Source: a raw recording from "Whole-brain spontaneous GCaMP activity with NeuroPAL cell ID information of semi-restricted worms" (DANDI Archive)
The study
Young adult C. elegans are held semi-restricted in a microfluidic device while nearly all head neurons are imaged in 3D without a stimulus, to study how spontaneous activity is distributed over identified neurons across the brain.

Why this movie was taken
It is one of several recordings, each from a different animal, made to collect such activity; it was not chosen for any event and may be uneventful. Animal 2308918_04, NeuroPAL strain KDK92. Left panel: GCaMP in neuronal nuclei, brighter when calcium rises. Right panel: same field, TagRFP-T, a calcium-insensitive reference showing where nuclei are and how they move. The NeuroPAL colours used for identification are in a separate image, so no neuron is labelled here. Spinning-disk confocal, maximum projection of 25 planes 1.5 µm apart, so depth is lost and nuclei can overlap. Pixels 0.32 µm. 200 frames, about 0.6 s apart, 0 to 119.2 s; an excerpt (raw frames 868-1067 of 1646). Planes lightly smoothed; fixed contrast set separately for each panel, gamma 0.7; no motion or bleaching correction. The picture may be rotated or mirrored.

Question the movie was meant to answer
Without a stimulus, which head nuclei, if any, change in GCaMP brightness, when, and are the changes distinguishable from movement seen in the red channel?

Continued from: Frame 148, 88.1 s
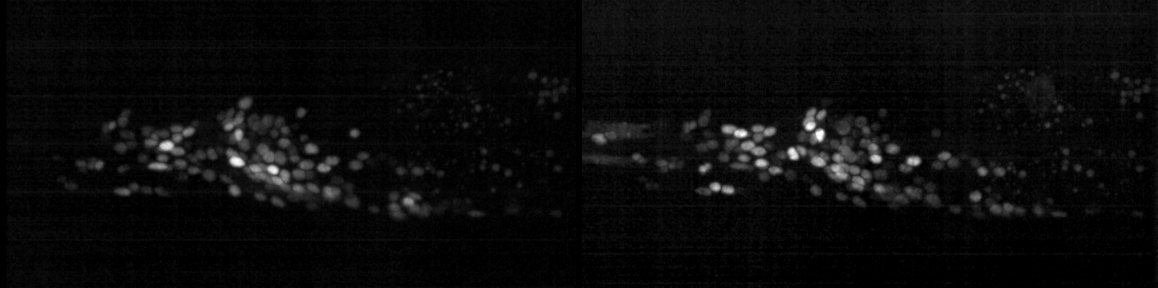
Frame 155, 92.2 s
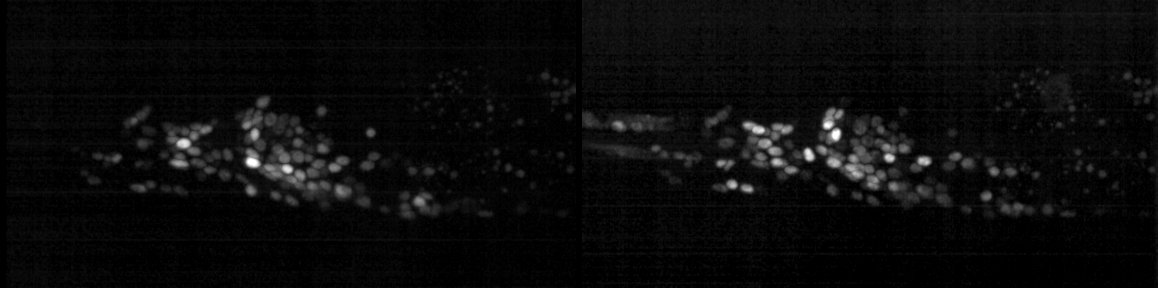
The head tops out its forward stroke and then pulls back. TagRFP-T nuclei in the anterior ganglion gain another 2-3 µm by 89.3 s, slowing as they go, then retract about 8 µm by 92.2 s. The retraction starts gently and reaches roughly 2-3 µm per 0.6 s at the end. The front of the main ganglion ends about 5 µm back and the retrovesicular row 3-4 µm, more than in many earlier retractions, so trunk slip probably adds to head-muscle shortening. The ventral anterior pair keeps spreading until about 91.0 s and draws together only as the retraction speeds up. A slight dorsal slope returns to the elongated anterior structures, perhaps from renewed dorsal muscle tension, though roll could do the same.

The bright neurons again do not follow the reversal: the front-edge, mid-ganglion and anterior GCaMP nuclei stay prominent, and no group switches. The mid-ganglion nucleus remains dimmer than on its earlier plateau while the front-edge one is back near the display ceiling, so a slow parting of the two stays possible, though TagRFP-T has also dipped a little at the mid-ganglion nucleus. The elongated ventral neuron of the anterior ganglion continues to brighten.

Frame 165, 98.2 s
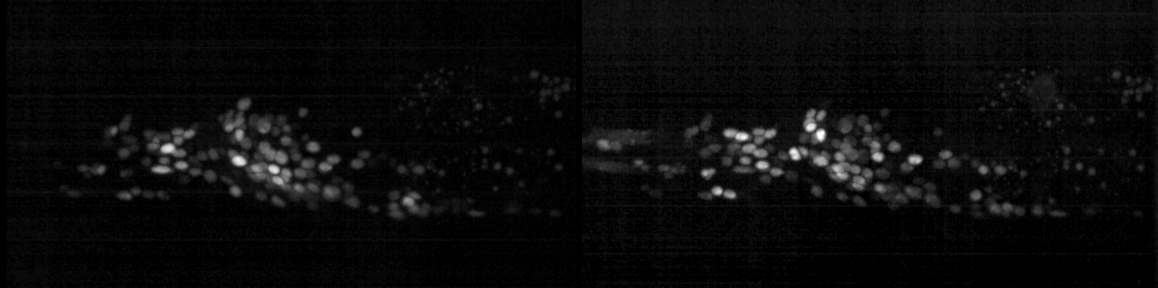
The head completes its retraction, rests, then extends again as the dorsal nose bend unwinds. TagRFP-T nuclei in the anterior ganglion move back about 3 µm by 93.4 s and hardly shift until about 95.8 s. They then advance slowly and, after 97.0 s, faster, ending about 5 µm ahead of their 92.2 s positions. The retrovesicular row also ends about 3 µm ahead, mostly in the final second. Forward trunk slip therefore probably contributes more than in most earlier strokes. The elongated anterior structures swing ventrally, beginning during the pause, so dorsal head muscle is probably relaxing before the push, though roll could contribute.

The front-edge neuron, active since about 53-56 s, loses about 12% of its GCaMP from 95.8 to 98.2 s, steadily over four frames and more than its TagRFP-T, so calcium is probably dipping. The dorsal mid-ganglion neuron that led the rise near 33 s brightens again, by about half, with flat TagRFP-T. A ventral-side neuron in the anterior ganglion, also bright in that earlier episode, more than doubles by about 96 s. This looks like a weaker repeat of that activity. The anterior neuron stays bright, and no broad group switches.

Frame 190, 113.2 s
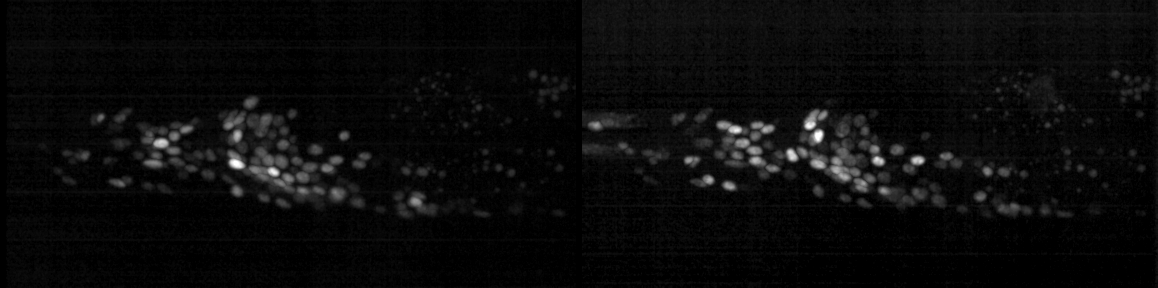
The front-edge neuron is still depolarized: its GCaMP nucleus regains its brightness by about 101-103 s and outshines its neighbours at 113.2 s, so the dip at 98.2 s was brief. This neuron has now probably been active for close to a minute, across many strokes in both directions. The ventral mid-ganglion and anterior neurons also stay bright. The dorsal mid-ganglion neuron peaks near 100 s and falls back, and the elongated neuron of the anterior ganglion starts to dim after about 102 s. The small ventral neuron below the ganglion's front again tracks the stroke, rising by about half during the forward hold and peaking at 106 s as retraction starts.

The head pauses at both ends of its stroke. TagRFP-T nuclei in the anterior ganglion advance about 4 µm by 100.6 s, hold until 105.4 s, retract 7 µm by 108.4 s, hold again to 110.8 s, then advance 5 µm. The main ganglion's front moves less, so the presumed nerve ring region stretches and shortens, probably through head-muscle tension.

The anterior ganglion also swings dorsally by 100.6-103.0 s, returns partway during the forward hold, and swings dorsally again at 113.2 s. Dorsoventral muscle balance can therefore change without a stroke, though roll could contribute.

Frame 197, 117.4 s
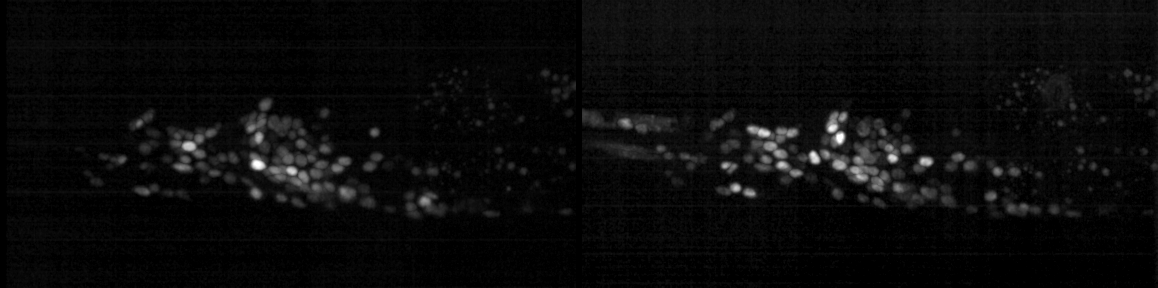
The head shortens again, with no matching change in calcium. After edging forward about 1 µm and resting until about 115 s, the TagRFP-T nuclei retract, fastest after 116.2 s. By 117.4 s, the foremost nuclei end about 10 µm behind their 113.2 s positions, the dorsal side of the anterior ganglion 8, the main ganglion's front 6 and the retrovesicular row 2-3. This gradient compresses the whole head, including the presumed nerve ring region, while some trunk slip carries its rear. Ventral anterior nuclei retract less than dorsal ones but move about 2 µm ventrally, so the tissue widens as it shortens. Head-muscle contraction, perhaps stronger dorsally, would do this, though roll could contribute.

The front-edge and anterior GCaMP nuclei stay bright throughout, again dissociating sustained depolarization from individual strokes. The mid-ganglion nucleus stands out less at 117.4 s, but nuclei crowd there as the tissue compresses, so falling calcium is only possible. No group switches.

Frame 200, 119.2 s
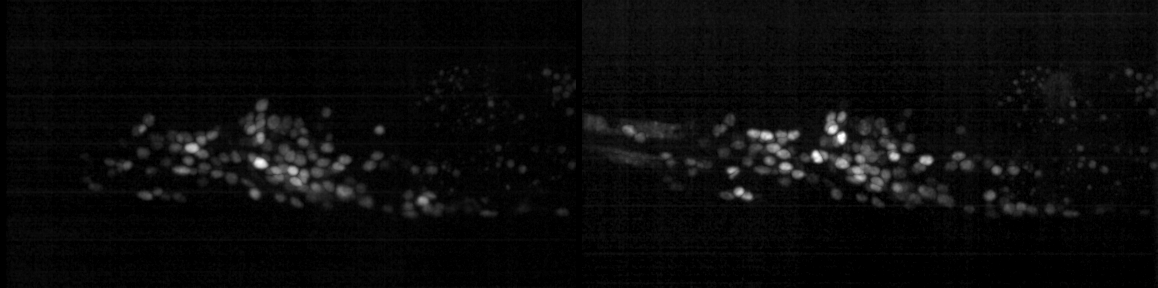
The head finishes shortening and its stroke begins to turn. TagRFP-T nuclei in the anterior ganglion and at the front of the main ganglion move back another 1-2 µm by 118.0 s, pause, then creep forward about 0.5 µm by 119.2 s; the retrovesicular row barely moves. From 118.0 to 118.6 s the anterior ganglion also shifts slightly under 1 µm ventrally, and its ventral pair keeps drawing together after retraction ends. Dorsoventral muscle tension is probably rebalancing at the turn, though roll could contribute.

The front-edge GCaMP nucleus stays brightest, losing a few percent, and the anterior one remains prominent. The ventral mid-ganglion nucleus dims by about another 10% and is now roughly a fifth below its 115 s level, about twice the accompanying loss of TagRFP-T, so a modest fall in calcium is somewhat better supported. The excerpt therefore ends with the front-edge group still dominant and the initially bright group low. Those groups exchanged activity over seconds to tens of seconds, separably from most head strokes, although overlap, saturation and missing identities leave the membership and behavioural meaning of each group open.

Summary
Most C. elegans neurons signal with graded potentials; depolarization opens calcium channels, and nuclear GCaMP reports the calcium with a lag. Here groups of head neurons exchange activity over seconds to tens of seconds while the head moves over seconds. The head slides toward the presumed nose until about 13 s, then makes repeated strokes of roughly 4-11 µm, with one longer advance of about 17 µm from 46 to 52 s. The ventral cord row usually moves least, so head-muscle shortening against a partly held trunk probably drives the strokes, with some slip. The nose bends ventrally near 45 and 51 s and dorsally near 86 s, though roll could contribute.

From about 4 to 14 s a set of neurons loses calcium together: two front dorsal-side neighbours, one in the gap ahead of the main ganglion, a small dorsal one and mid-ganglion cells. The bright early pair outlasts them; its rear member declines from about 16 s and the other mainly from 24 s. From about 28 to 42 s the front-edge neuron on the ventral side, a mid-ganglion neuron and the front dorsal-side neighbours rise together. At 43-50 s the small dorsal neuron, one of the early pair and the gap neuron return while the front-edge and mid-ganglion neurons dip; by 55-58 s this has reversed. The front-edge neuron then stays high to 119.2 s apart from a brief dip near 98 s, and an anterior neuron is bright throughout.

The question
Yes, in part. At least twenty of about seventy nuclei followed, mostly in the main ganglion, change at least twofold in GCaMP without a stimulus, while their TagRFP-T changes much less. The clearest are the gap neuron (up and down four- to fivefold, high at 0-5 and 47-51 s), the small dorsal neuron, the early pair, the ventral mid-ganglion neuron (about fourfold up at 30-43 s) and the front-edge neuron. Neighbouring cells change in opposite directions, and most changes span strokes in both directions, so movement alone is unlikely. The slow easing of the mid-ganglion neuron after 70 s is less certain, because its TagRFP-T also falls. The coordinated changes resemble a switch between states in a subset of neurons; projection overlap, saturation and unlabelled identities leave its full extent unresolved.

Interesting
1. Two groups of neurons alternate: one bright at the start and at 45-51 s, the other near 40 s and after 53 s. In other restrained worms backward (AVA) and forward (RME) neurons are anti-correlated in this way (PMC13661047), so these may be opposing motor states (moderate confidence for the opposition, low for its meaning). Test: 3D tracking, NeuroPAL identification and correlations over the full recording.

2. The front-edge neuron's plateau of about a minute does not follow individual strokes. It could reflect a lasting behavioural state or intrinsic bistability (moderate confidence for the dissociation, low for its cause). Test: identify the cell, inhibit it optogenetically, and record its voltage.

3. A small ventral neuron below the main ganglion's front behaves differently: it brightens during forward holds and peaks near 17, 62, 71, 106 and 116 s, about when retraction starts, while its TagRFP-T stays flat. It could help trigger retraction or sense stretch, as SMDD head motor neurons can (PMC6010301) (low to moderate confidence: one cell picked from many, one animal). Test: identify it, look for the same timing in other animals, and silence it.

4. Nose bending and head shortening can separate: the ventral bend accompanies retraction at 44.9 s but extension at 50.9 s. Partly independent control of dorsoventral balance and overall muscle tension is possible (low to moderate confidence, because of roll). Test: image calcium in dorsal and ventral head muscles while tracking roll in 3D.

